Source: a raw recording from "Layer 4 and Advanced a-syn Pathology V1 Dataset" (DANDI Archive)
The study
Alpha-synuclein preformed fibrils, which seed Lewy-like aggregates, were injected into mouse primary visual cortex (V1), and neuronal calcium was later imaged there in vivo. Layer 4 was followed 3-6 months after injection; another mouse line was used for advanced pathology. The file does not say whether this mouse got fibrils or was a control.

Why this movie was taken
It is one of many runs, not chosen for its content. Live Scnn1a-Cre:GCaMP8s mouse 1805, 3 months after injection, two-photon imaging 480 µm deep. GCaMP8s, targeted mainly to layer 4 excitatory neurons, brightens when they fire; it does not label aggregates. The run is labelled DG, read as drifting gratings; stimulus times are not stored. Left: fluorescence, fixed contrast over a narrow raw range. Right: dF/F in the same field against each pixel's 30th percentile in this clip, 0% (black) to +56% (white); fine speckle is noise, embossed edges are motion. Excerpt of raw frames 649-1248 of 1500, taken at 10 Hz, four averaged per frame (0.4 s), 0-59.6 s; brief events are blurred. Frames were rigidly aligned and smoothed. Scale not recorded; view may be rotated or mirrored.

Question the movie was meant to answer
Which cells in this field change their calcium signal during the visual stimulation run, when, and are the changes shared between cells?

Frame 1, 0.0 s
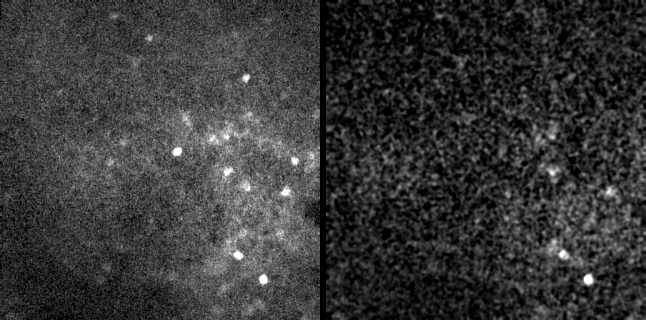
The system is a patch of mouse primary visual cortex about 480 µm down, where layer 4 excitatory neurons receive visual input from the thalamus and pass it to other cortical layers while local inhibition restrains them. When such a neuron fires, calcium enters through voltage-gated channels and binds GCaMP8s, so its soma brightens and then fades as calcium is cleared. In mouse V1 generally, drifting gratings drive subsets of cells according to orientation, direction and receptive field position, and neighbours often differ in preference. The run asks who responds, when and how jointly, against the study's question of whether alpha-synuclein seeding alters this circuit; this mouse's treatment is unknown.

The clip opens mid-run with activity already uneven. Two nearby lower somata are well above their own baselines, one of them saturating the dF/F scale, while the central soma, one beside the dark gap and one in the neuropil band are moderately raised, at about 30-35%. The surrounding neuropil is weakly raised, probably from active dendrites and axons plus out-of-focus cells. Several equally bright somata barely register in dF/F, so they sit near their usual level; strong expression, sustained firing or raised resting calcium could each explain that. Many labelled cells may be silent and too dim to see. One frame cannot tie the active cells to a grating.

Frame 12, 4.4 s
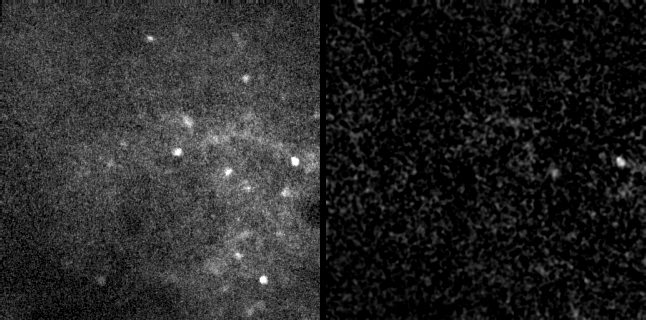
Activity passes from one small set of neurons to another rather than rising across the population. The opening pair stops first: one soma is near baseline by 0.8 s, and its partner follows by about 1.6 s as calcium is cleared. That partner stays bright in raw fluorescence at its baseline, so brightness alone is not a measure of firing. Meanwhile the central soma, moderately raised at the start, climbs to saturate the dF/F scale around 1.2-2.4 s, a plateau that probably reflects repeated spikes. It has lost more than half of that by 3.6 s but keeps a modest signal through 4.4 s, so firing has probably slowed rather than stopped. A bright soma near the vascular-looking dark gap climbs from about 1.2 s and remains strong at 4.4 s, outlasting it.

Other cells overlap with these two: an upper soma and one below the gap are raised from about 1.2 to 3.6 s, the distant lower soma joins near 2 s, and the upper-central soma begins a slow rise at about 2 s. Different stimulus preferences could produce this staggering, but so could spontaneous firing. The final field-wide dF/F drop includes cell-poor areas, so quieter neuropil cannot be inferred from it alone.

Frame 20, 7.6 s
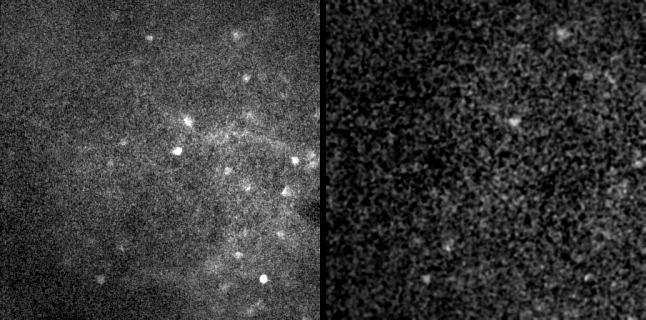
Different neurons take over again, with overlapping responses of quite different lengths. The soma near the dark gap strengthens to near the top of the dF/F scale by 4.8 s, stays high at 5.6 s, then falls close to baseline by 6.4 s; renewed spiking probably topped up its calcium before clearance won. The central soma's modest residue ends by 6.0 s. The upper-central soma, already weakly raised, strengthens from 4.8 s and is still raised at 7.6 s, a plateau too long for a single spike's GCaMP8s transient and so probably sustained or repeated firing. A lower soma below the gap is brief by contrast, bright at 5.6 s, weak at 6.0-6.4 s, and bright again at 6.8-7.2 s, which suggests separate bursts, although its dip coincides with a low background.

At 6.8 s a previously dim soma at the top and the distant lower soma rise nearly together, and a small cell near the latter joins by 7.2 s. Shared drive could recruit them. The whole background also rises then, after a dip at 6.0-6.4 s, so arousal-linked neuropil activity or a focus shift could also contribute, but each of these somata exceeds its own surroundings.

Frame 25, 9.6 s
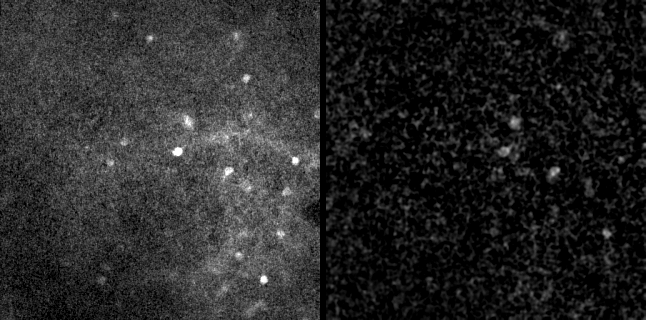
One neuron keeps firing while others join it briefly and in turn. The upper-central soma strengthens again to near the top of the dF/F scale at 8.0 s and is still raised at 9.6 s. Its response now spans more than 7 s counting its slow start near 2 s, so renewed spiking is probably replenishing its calcium against clearance. By contrast, the distant lower somata that rose around 7 s are near baseline by 8.4 s, so that joint event was short.

A soma near the dark gap flashes at 8.8 s and is nearly back by 9.2 s, consistent with a brief burst, while the dim top soma is raised again at 8.8-9.2 s. A central soma begins rising at 8.8 s, is strong at 9.2 s and is already falling at 9.6 s, when a soma below the gap and the brightest mid-field soma, a neighbour of the sustained cell, rise together. These last rises occur as the background falls, so a field-wide brightening cannot explain them. Their staggering could reflect different tuning, but spontaneous firing remains possible.

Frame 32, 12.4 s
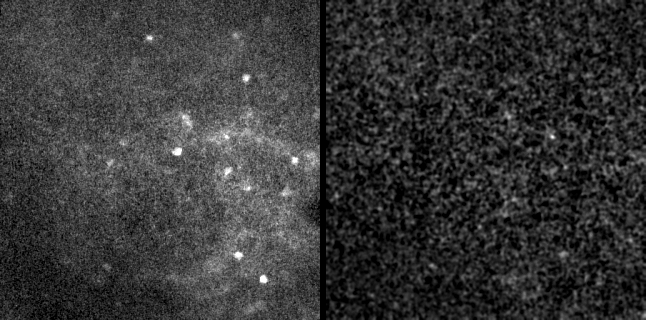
Three widely separated neurons now peak together, the clearest shared event so far. The central soma, fading at 9.6 s, regains strength from 10.4 s and saturates the dF/F scale at 10.8-11.2 s, so its response was not ending but was probably renewed by more spikes. An upper soma, raised from 10.4 s, and one on the far side of the field are also near saturation at 11.2 s. All three have dimmed by 11.6 s and are near baseline by 12.4 s, the far cell falling fastest. Other bright somata stay near baseline and the surrounding background is low at 11.2 s, so a general brightening is unlikely. Common visual drive or arousal could align them, as could chance.

The upper-central soma is still moderately raised at 11.2 s and then falls by half at 11.6 s, ending about 9 s of activity. As the trio fades, a small soma in the bright neuropil band and a small one beside the distant lower soma rise at 11.6 s, peak at 12.0 s and weaken by 12.4 s. The upper member of the lower pair joins them at 12.0 s without its partner, so this is a second, staggered group.

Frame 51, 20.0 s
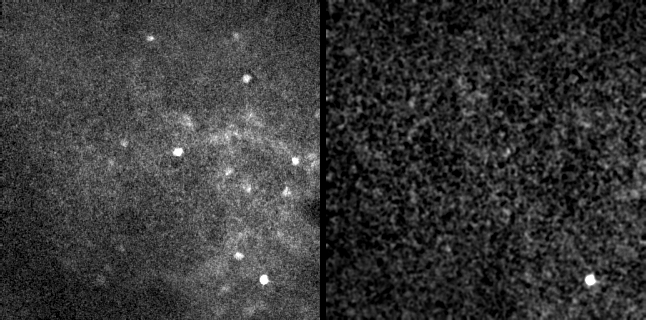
After a mostly quiet spell broken by one brief central-soma burst at 14.0-14.4 s, the network recruits its strongest multi-cell event and relays it without a gap. By 16.0 s three lower somata are raised together, two neighbours and the distant one, while the surrounding neuropil stays low, so the calcium rise is specific to those cells. At 16.4 s the upper neighbour has dropped, but the lowest and distant somata are at their peak and the topmost bright soma has joined them at similar strength. A second upper soma follows at 16.8 s and peaks at 17.2 s. The lower cells fade by 17.6-18.4 s, whereas the two upper somata stay raised for 2-3 s and fade together by about 20.0 s; longer firing in the upper cells could explain the difference.

The lowest soma, almost at baseline by 18.8 s, climbs again to saturate the dF/F scale at 20.0 s, now without its former companions. It must have fired anew, and its coupling to them is not fixed. It was bright even when quiet, so high resting fluorescence here does not mean unresponsiveness. Successive gratings could recruit such partly overlapping groups, but spontaneous firing could too.

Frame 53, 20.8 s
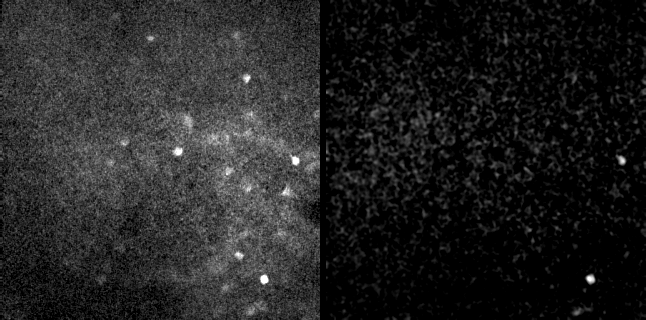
The lowest soma holds its calcium high while a second neuron starts firing, so activity here is handed over with overlap. The lowest soma still saturates the dF/F scale at 20.4 s and has slipped only slightly by 20.8 s, so its calcium has stayed high for at least 0.8 s. Repeated spikes probably sustain it, though slow clearance after one strong burst would look similar. A bright soma near the dark gap, at baseline at 20.0 s, is up by 20.4 s and remains raised at 20.8 s.

The lowest cell's near neighbour rises only faintly at 20.4 s and is gone by 20.8 s, too weak to count as a shared response.

Background dF/F falls steeply by 20.8 s, most strongly around the lower cells, and includes cell-poor tissue. Quieter neuropil, focus or tissue tilt could each contribute and may exaggerate the lowest soma's decline, but none explains the other soma's rise against that fall.

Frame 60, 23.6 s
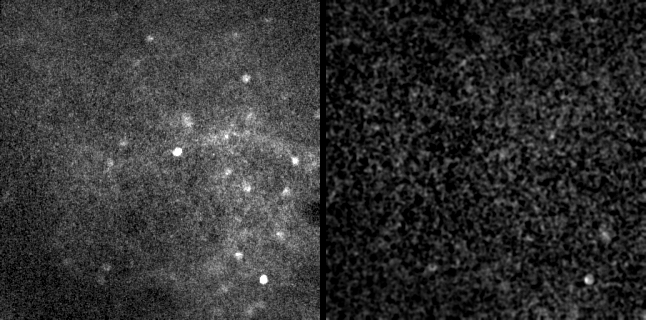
The network lets its strongest responses die away and replaces them with weaker ones. The soma near the dark gap is already dimmer at 21.2 s and at baseline by 21.6 s, while the lowest soma declines more gradually and has settled by 22.4 s. Firing has probably slowed enough for calcium clearance to win, although the low background at 21.2-21.6 s could exaggerate both falls.

The brightest mid-field soma then rises moderately at 22.4 s, is strongest at 22.8 s as the background falls again, and has weakened by 23.2 s. Most of the cell body brightens, so a short burst is plausible, but it coincides with a background dip and a focus change could contribute. A soma below the gap climbs weakly from 22.4 s and remains raised at 23.6 s, outlasting it; modest continued firing is likely.

The lowest soma stands out again at 23.6 s, suggesting renewed firing. The background rises across the field from 23.2 s, including cell-poor tissue, so shared network activation cannot be inferred from the rebound.

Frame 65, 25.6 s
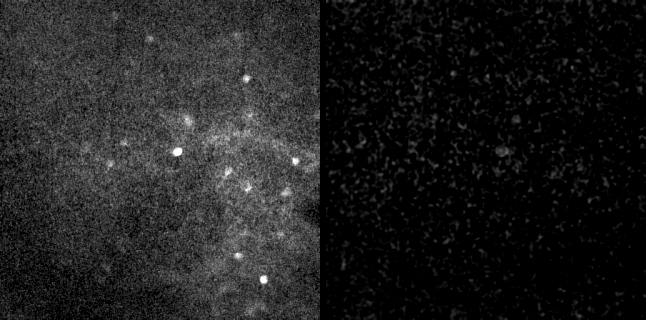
The neurons in this field enter a lull of about 2 s, in which no soma makes a strong, sustained response. The lowest soma's rebound is over by 24.0 s, so it was at most a brief burst. When the background brightens more widely at 24.4 s, that soma does not stand out again, so a general brightening is a weaker explanation for its rise at 23.6 s. It stays bright in raw fluorescence while sitting at baseline, as in earlier pauses. The soma below the gap also fades into the background, and the upper-central soma is weakly raised through 24.4-25.2 s within generally brighter neuropil.

At 25.6 s the brightest mid-field soma and that upper-central neighbour are weakly raised against a very low background. They showed the same faint pairing at 24.0 s, also during a background dip, and the mid-field cell's stronger rise at 22.8 s came in a dip too, so a focus shift that favours these cells is as plausible as weak shared firing. The cause of the field-wide fall itself is not shown. A gap between gratings could produce this quiet, as could a spontaneous lull.

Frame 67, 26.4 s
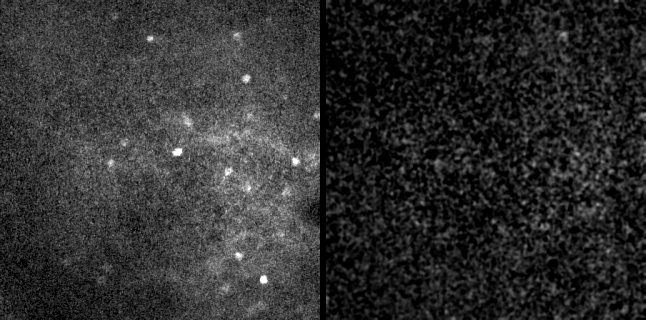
The lull continues: no neuron in this field makes a strong response, so the layer 4 population remains mostly at rest or fires too little to detect. The weakly raised mid-field pair is lost by 26.0 s just as the background recovers. That makes a focus shift the better reading of their faint pairing, and weak shared firing less likely.

A small soma on the sparsely labelled side rises slightly at 26.0 s and has almost merged with the background by 26.4 s, at most a small burst. A soma near the top is faintly raised at both times, perhaps from a few spikes, but the signal is marginal.

Background dF/F climbs through 26.4 s, most in the densely labelled neuropil near the dark gap. Activity in dendrites and axons could contribute, but cell-poor tissue brightens too and no nearby soma stands out, so neuropil drive cannot be separated from focus.

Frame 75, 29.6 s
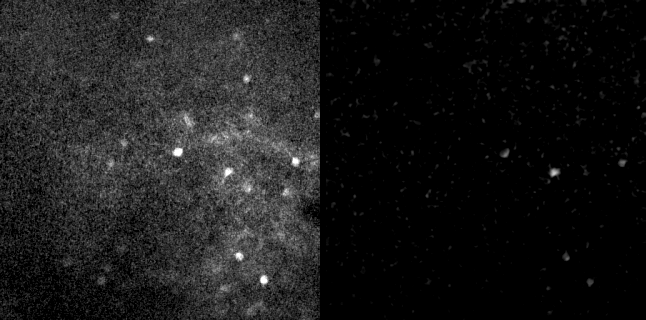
The lull ends as the central soma fires in two separate episodes, the first alongside other cells. It brightens strongly at 26.8 s together with a thin process beneath it, probably a proximal dendrite where back-propagating spikes admit calcium. It is near baseline by 27.6-28.0 s, then strong again at 28.4 s and still raised at 29.6 s. Renewed spiking best explains this, because clearance alone cannot restore the signal. A dim top soma, one below the gap and a small lower one are weakly raised at 26.8-27.2 s, and a soma at the field edge peaks strongly at 27.2 s before fading by 27.6-28.0 s, so several cells share this first episode. Denser neuropil brightens too, but these somata exceed it.

The lowest soma is moderately raised from 27.6 s, while the central cell is quiet, and weakens by 29.2-29.6 s. Its neighbour joins by 29.2 s and is fading at 29.6 s, so their activity overlaps only partly.

At 29.6 s background dF/F collapses everywhere. The bright soma near the dark gap is faintly raised both before and during the fall, consistent with weak firing, whereas the brightest mid-field soma stands out mainly with the collapse, as at 25.6 s, so a focus effect is at least as likely there.

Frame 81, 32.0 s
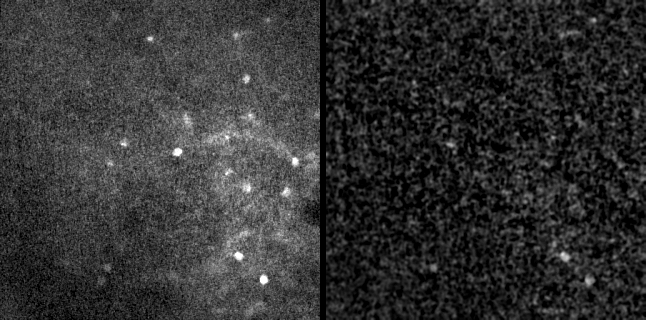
The network stays sparsely active, passing activity between neurons while a lower pair keeps responding. The central soma is still strong at 30.0 s, fades by 30.4 s and is at baseline by 30.8 s, so its second episode lasted about 2 s and probably ended as calcium clearance overtook slowing firing. A bright soma above the dark gap peaks moderately at 30.4 s and is gone by 31.2 s. Because it outlasts the background collapse at 29.6 s, real firing is likely; the brightest mid-field soma, lost by 30.0 s, still fits focus.

The soma beside the gap rises sharply at 31.2 s, holds at 31.6 s and is lost by 32.0 s. A small distant soma on the sparsely labelled side peaks at 31.6 s, so the two overlap without matching. The lowest soma remains modestly raised throughout, while its neighbour flickers, dropping out at 30.4 and 31.2 s and strongest at 31.6-32.0 s. Shared input could favour this pair, but crescent-shaped signals suggest that motion contributes.

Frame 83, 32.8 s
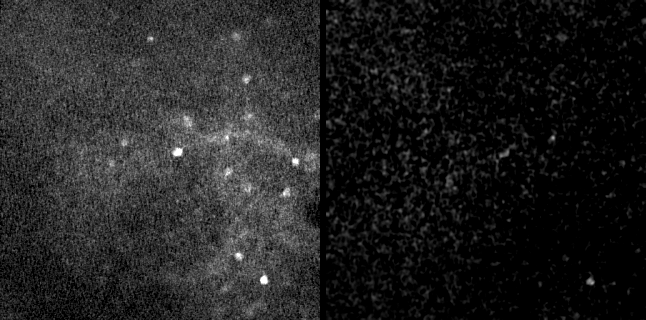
The lower pair separates again, with one neuron losing its signal while the other keeps or regains calcium. The upper member stays moderately raised at 32.4 s and is almost at baseline by 32.8 s, so its firing has probably stopped, although a steep background fall may exaggerate the drop. The lowest soma does the reverse, weakening at 32.4 s and standing out again at 32.8 s. A small new burst could do this, and so could a change of focus. Their mismatched timing again argues against tightly shared drive.

The small soma in the neuropil band is faintly raised at 32.4 s, before the background falls, and still at 32.8 s, so weak firing is plausible. The brightest mid-field soma appears only with the collapse, as at 25.6 and 29.6 s, and as an irregular edge, which strengthens the focus or motion reading. The background falls most on the densely labelled side, which tilt or quieter neuropil could each produce.

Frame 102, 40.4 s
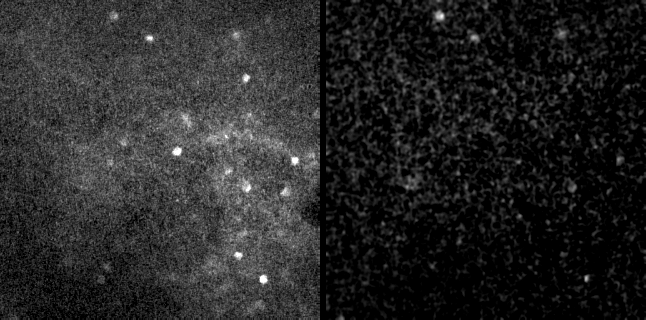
The population emerges from a quiet spell into another relay of partly shared responses. After little somatic activity at 34.0 s, the upper member of the lower pair is moderately raised at 34.8-35.2 s, with weaker rises in an edge soma and the far-side cell. The distant lower soma, part of the joint event at 16 s, then fires alone among the lower cells: strong at 36.4 s together with a brief signal beside the dark gap, lower at 36.8 s, and building to a second peak at 38.4 s before weakening at 39.2 s. Two peaks within about 3 s suggest repeated spikes.

From 38.4-38.8 s other cells join, and at 39.2 s four somata are active together: an upper one, one beside the dark gap, one below the neuropil band and the upper lower-pair cell. The topmost bright soma is weakly raised with them. The background is higher too, but the brightest mid-field and lowest somata do not join, so general brightening is insufficient. Their onsets differ, since the pair cell was already up at 38.4 s.

By 40.4 s this group has mostly faded and three top somata are raised instead, one strongly after building from 39.6 s. Different tuning to successive gratings could explain the handover, as could spontaneous firing; because all three lie near the top, tilt may strengthen the weaker two.

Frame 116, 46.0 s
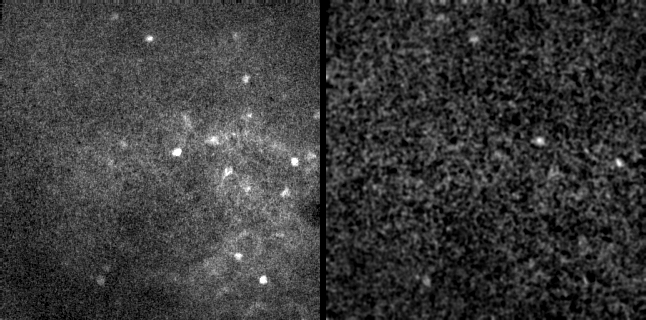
The top group's calcium is cleared, and after a pause the network resumes with small, brief responses in turn. Two of the three top somata are still raised at 40.8 s, when a soma below the neuropil band and one at the gap-side edge are weakly raised too. The top group is lost or faint at 41.2 s, as the background collapses, and remains near baseline at 42.4 s after it has partly recovered, so its activity really had ended.

The upper member of the lower pair rises from 42.8 s, peaks moderately at 43.2 s without the lowest soma and is near baseline by 44.0 s, again showing that the two are not tightly coupled. The small soma beside the distant lower one, active earlier at 12.0 s, is briefly raised at 43.6-44.0 s.

A soma in the neuropil band stands out at 45.2 s, when its surroundings are low, and is stronger at 46.0 s, so cell-specific, probably repeated firing is likely. The bright soma near the dark gap appears to join at 46.0 s, but its narrow signal sits at the cell's edge and the background has risen, so motion may contribute; shared recruitment is uncertain.

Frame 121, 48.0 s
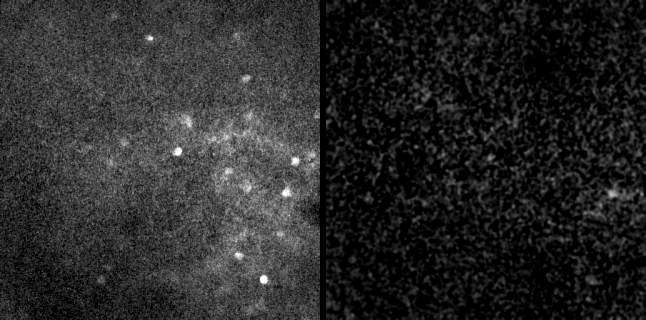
The network relays a short burst of activity between neighbouring neurons, then falls almost quiet. As the soma in the neuropil band fades at 46.4 s, the central soma just below it, faintly raised at 46.0 s, becomes strong. It has dimmed by 46.8 s and merges with the background by 47.2 s, consistent with a brief burst followed by calcium clearance. This is the same cell that fired at 1-3, 9-11, 14 and 27-30 s, so it is one of the field's most recurrent responders. A soma farther below is raised only at 46.8 s.

The topmost bright soma is moderately raised at 46.4-46.8 s, and the distant lower one weakly through 47.2 s, overlapping the relay; the top signal narrows to an edge, so motion may contribute. The doubtful partner near the dark gap fades at 46.4 s, leaving shared recruitment unsupported.

At 47.2 s the background rises without clear somatic responses, then falls by 48.0 s. The soma beside the gap, faint at 47.6 s, now stands out; modest firing is plausible, but nearby tissue is also relatively spared, so tilt or focus could contribute.

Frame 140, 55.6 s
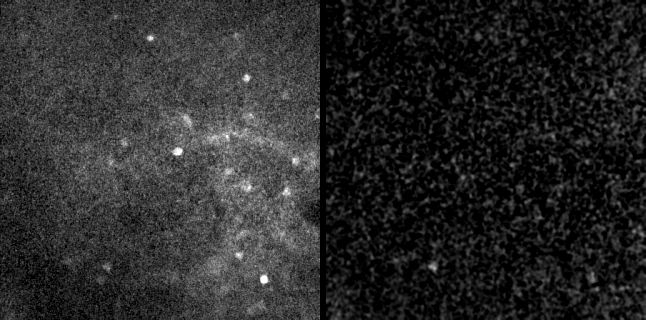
The network stays mostly quiet, with one weak joint event and then single neurons responding in turn. At 48.8 s the central soma, the bright soma near the dark gap, a cell just above the neuropil band and the far-side cell are raised together. Several of these signals are elongated or edged, so motion may contribute and the sharing is uncertain. The cell above the band persists at 49.2 s against a very low background, which makes real firing likelier there, and it is near baseline by 50.4 s, as the field-edge cell that fired at 27.2 s brightens until 51.2 s. The surrounding rise at 50.4 s is broad and strongest in sparsely labelled tissue, so focus or tilt is as plausible as neuropil activity.

The upper member of the lower pair is moderately raised at 52.0 s, with only a faint signal from the lowest soma, and still stands out alone at 52.4 s when almost all background signal has gone. That makes its firing cell-specific and again shows the pair apart. An upper soma then brightens at 54.4 s and has returned near baseline by 55.2 s. At 55.6 s the small cell beside the distant lower soma is raised for the third time, after 12.0 and 44.0 s; it is easily overlooked at rest because it is so dim. Successive gratings or spontaneous firing could produce this sequence.

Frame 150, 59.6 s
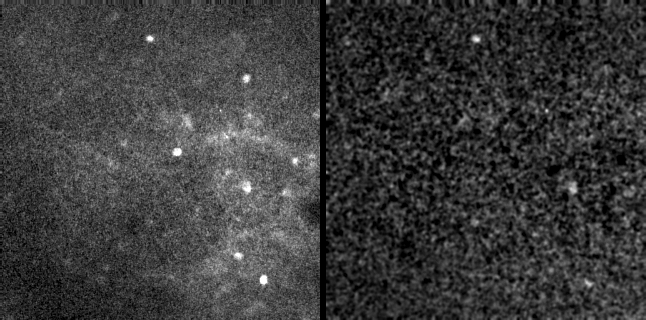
The network moves from near-quiet into one more partly shared response, in two upper neurons. The small cell beside the distant lower soma is already fading at 56.4 s, consistent with a brief burst, and the lowest soma is weakly raised then. At 56.8 s the background collapses and the brightest mid-field soma appears as a crescent, as in earlier collapses, so focus or motion remains likelier than firing.

The topmost bright soma rises from 58.0 s and by 58.4 s is near saturation, with another upper soma moderately raised. Both persist at 58.8-59.2 s, but by 59.6 s only the topmost clearly remains, again showing overlap without equal strength or duration. These same two cells were active together around 17-19 s and, weakly, at 39 s, so this is a recurring partnership. A soma below the neuropil band now brightens in raw fluorescence and dF/F, suggesting new firing. The background rises widely while some bright somata fall below it, so focus may contribute.

Across this minute, neurons respond in small, changing groups; without stimulus times, visual drive cannot be separated from spontaneous activity, and an effect of alpha-synuclein cannot be judged.

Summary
Layer 4 excitatory neurons receive thalamic input; their spikes admit calcium, which brightens GCaMP8s until it is cleared. Here activity moves among small, changing groups while most visible cells stay near baseline at any moment. It is densest early: about three of the 27 followed somata are clearly raised at once in the first 10 s and fewer than one in the last 20 s. The lower pair, active at 0.0 s, soon fades, and other somata follow with overlapping responses. The upper-central cell rises slowly from about 2 s and stays active to about 11 s, probably through renewed spiking. Three widely separated cells peak together at 11.2 s. Three lower cells are active at 16.0 s; at 16.4 s the topmost bright soma joins two of them, and another upper soma follows.

A lull at about 24-26.4 s ends when the central soma fires twice, at 26.8-27.2 s with several others and at 28.4-30.4 s. The distant lower soma is active at 36.4-39.2 s, four cells overlap at 39.2 s, and three top cells follow at 40.4 s. Mostly brief responses then lead to a two-cell event at 58.4-59.2 s. The background repeatedly falls by roughly 12% everywhere, for reasons the movie does not settle.

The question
The movie answers this partly. Which cells change, and when, is reasonably clear for strong responses: the lower pair (0.0 and 16.0 s), the central soma (1.2-2.4, 9.2, 10.8-11.2, 14.4, 26.8-30.4 and 46.4 s), the soma near the dark gap (1.6-5.6 s), the upper-central soma (2-11 s), the lowest soma alone (20.0-20.8 s), the distant lower soma (16.0-16.8 and 36.4-38.8 s), an edge soma (27.2 and 50.4 s) and the topmost bright soma (16.4-19.2 and 58.0-59.6 s).

Sharing is partial and brief, best supported at 11.2, 16.0-16.8, 39.2 and 58.4-59.2 s; at 40.4 s, tilt may strengthen two of the three. The topmost and another upper soma are the clearest repeated partners, active together at 17-19, weakly at 39, and at 58-59 s. Membership and duration vary, and no response recruits the whole population. Weak signals during background changes remain uncertain. Somatic peaks show no reliable common rhythm, and without stimulus times or treatment the movie cannot show visual tuning or any alpha-synuclein effect.

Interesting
First, the brightest mid-field soma stays bright with only modest rises (about 20-27% at 9.6-10.0, 22.4-22.8 and 56.8 s), two of them in background dips, whereas the lowest soma is also bright at rest yet responds strongly. High expression, raised resting calcium or steady firing could explain the weakly responsive cell. Its weakness here is fairly sure; the cause is not. Longer recordings, a calcium-insensitive co-label and targeted electrophysiology would separate these.

Second, the lower pair rises together at 0.0, 16.0 and 31.6-32.0 s, but the lowest cell is alone at 20.0 and 27.6 s and its partner at 34.8, 43.2 and 52.4 s. The cells may share some input while differing in tuning, or coincide by chance. Confidence in their separation is high, but low in shared input. Trial-aligned tuning and noise correlations across repeats, with shuffled controls, would test it.

Third, part of the background fluctuation (about 2% in amplitude, a minority of the variance) repeats every 4 s. Two other grating runs, one from this mouse, have the same 4 s rhythm; a spontaneous run from another mouse does not, and two further grating runs show it weakly or not at all. A stimulus cycle driving neuropil, or stray stimulus light, could produce it; movement-related axial shifts, known to alter fluorescence in awake mouse V1 (PMC7318612), could cause the larger collapses. Confidence is moderate in the rhythm and low in its source. Stimulus timestamps, running and pupil records, and a static red reference would help.

